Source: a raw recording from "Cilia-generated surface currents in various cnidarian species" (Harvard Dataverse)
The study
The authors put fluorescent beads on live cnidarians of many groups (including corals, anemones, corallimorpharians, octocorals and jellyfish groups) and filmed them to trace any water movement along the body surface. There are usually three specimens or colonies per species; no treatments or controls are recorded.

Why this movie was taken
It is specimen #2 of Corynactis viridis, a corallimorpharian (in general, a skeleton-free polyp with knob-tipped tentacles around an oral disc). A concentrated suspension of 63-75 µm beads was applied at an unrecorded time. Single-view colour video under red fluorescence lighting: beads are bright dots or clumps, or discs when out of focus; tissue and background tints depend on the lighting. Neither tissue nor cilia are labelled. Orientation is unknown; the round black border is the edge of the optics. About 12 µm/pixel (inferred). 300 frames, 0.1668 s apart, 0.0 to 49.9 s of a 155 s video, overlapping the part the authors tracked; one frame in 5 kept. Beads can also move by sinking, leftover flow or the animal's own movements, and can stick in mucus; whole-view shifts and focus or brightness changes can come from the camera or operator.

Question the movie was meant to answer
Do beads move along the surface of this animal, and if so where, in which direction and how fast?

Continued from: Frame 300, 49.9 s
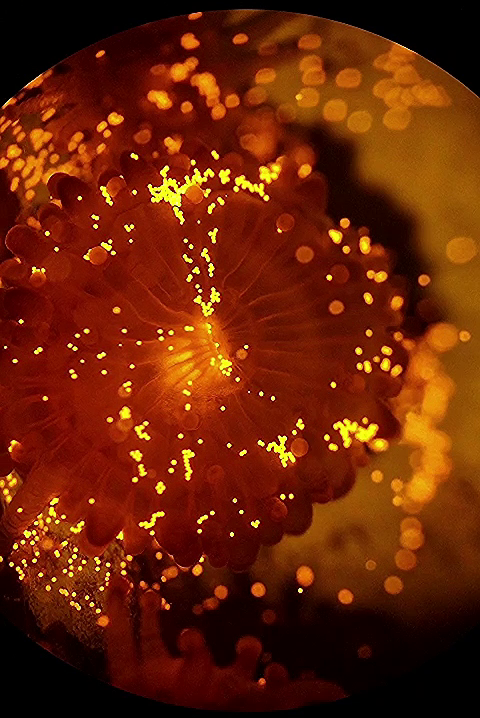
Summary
The polyp first clears particles toward the rim of its oral disc and then gathers those near its centre to the mouth. From 0 to about 15 s, loose beads crept outward across the bare sector, at a median of about 24 µm/s falling to 16 µm/s, past acrospheres that moved outward at only about 2-9 µm/s; the central pile rearranged but hardly travelled. From about 15-18 s, beads across the mouth from the bare sector turned inward, and by 25-29 s material was converging from every side. The pull quickened from about 20 µm/s to 50-80 µm/s by the end. Meanwhile outward clearing ran down: after about 30 s marginal beads mostly rode on a disc that was itself spreading by some 200 µm. The pile shrank to a sparse row along a slit, probably the mouth, as a banded glow grew beneath the oral tissue beside it from about 43 s. Swallowing is the likeliest explanation. Cilia acting through mucus probably drive the transport, with pharyngeal cilia or lip muscle taking beads in, but none of these was seen directly. The tentacles made no feeding movement.

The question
Largely answered. Beads do move along the surface. Outward motion on the bare-sector side (0.0 to about 25 s) slows from about 24 to 10 µm/s, with the fastest beads at 40-50 µm/s; part of it, and nearly all of it after about 30 s, is the tissue spreading. Inward motion begins at 15-18.5 s on the opposite side and then dominates the centre, at about 30 µm/s by 21-25 s, 40 µm/s by 34 s and 50-80 µm/s by 41-50 s. Beads converging from all sides, some against the water overhead (49.9 s), argue against one slope or current. Beads off the disc, at up to about 280 µm/s, report ambient water or sinking. The movie cannot separate cilia, mucus contraction and muscle, and speeds rest on an inferred scale.

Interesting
First, central beads vanish as a banded glow grows beside the slit (28.9 to 49.9 s). The polyp may ingest inedible particles, held between mesenteries; another specimen of this species likewise loses its central beads within 50 s, and sea anemones elsewhere swallowed most unflavoured plastic pellets offered [PMC12998434]. I am fairly confident of swallowing, less so of where the beads lie. Dissection or optical sectioning, then watching for egestion, would test this.

Second, inward gathering starts near the mouth at about 15-18 s while the rim still clears, and the rim's clearing then fades. Particle load or contact might trigger a ciliary reversal, or mucus might simply be pulled into the mouth; in black corals ciliary flow carries particles to the mouth and occasionally particles are ejected from it [PMC13319206]. My confidence in a true reversal is low. High-speed imaging of cilia, with and without food extract, would distinguish these.

Third, the bare-sector margin loses about three quarters of its bead signal while defocused clumps build up just beyond it (0.0 to 49.9 s), and one bead group is seen to slide along a tentacle and leave its tip (34.4 to 47.1 s). The margin therefore sheds particles, perhaps in mucus, although ambient flow may deliver some of the clumps. My confidence is moderate to high that shedding occurs, low as to the force. Tracking beads over the tentacle tips in still water, with mucus stained, would test it.

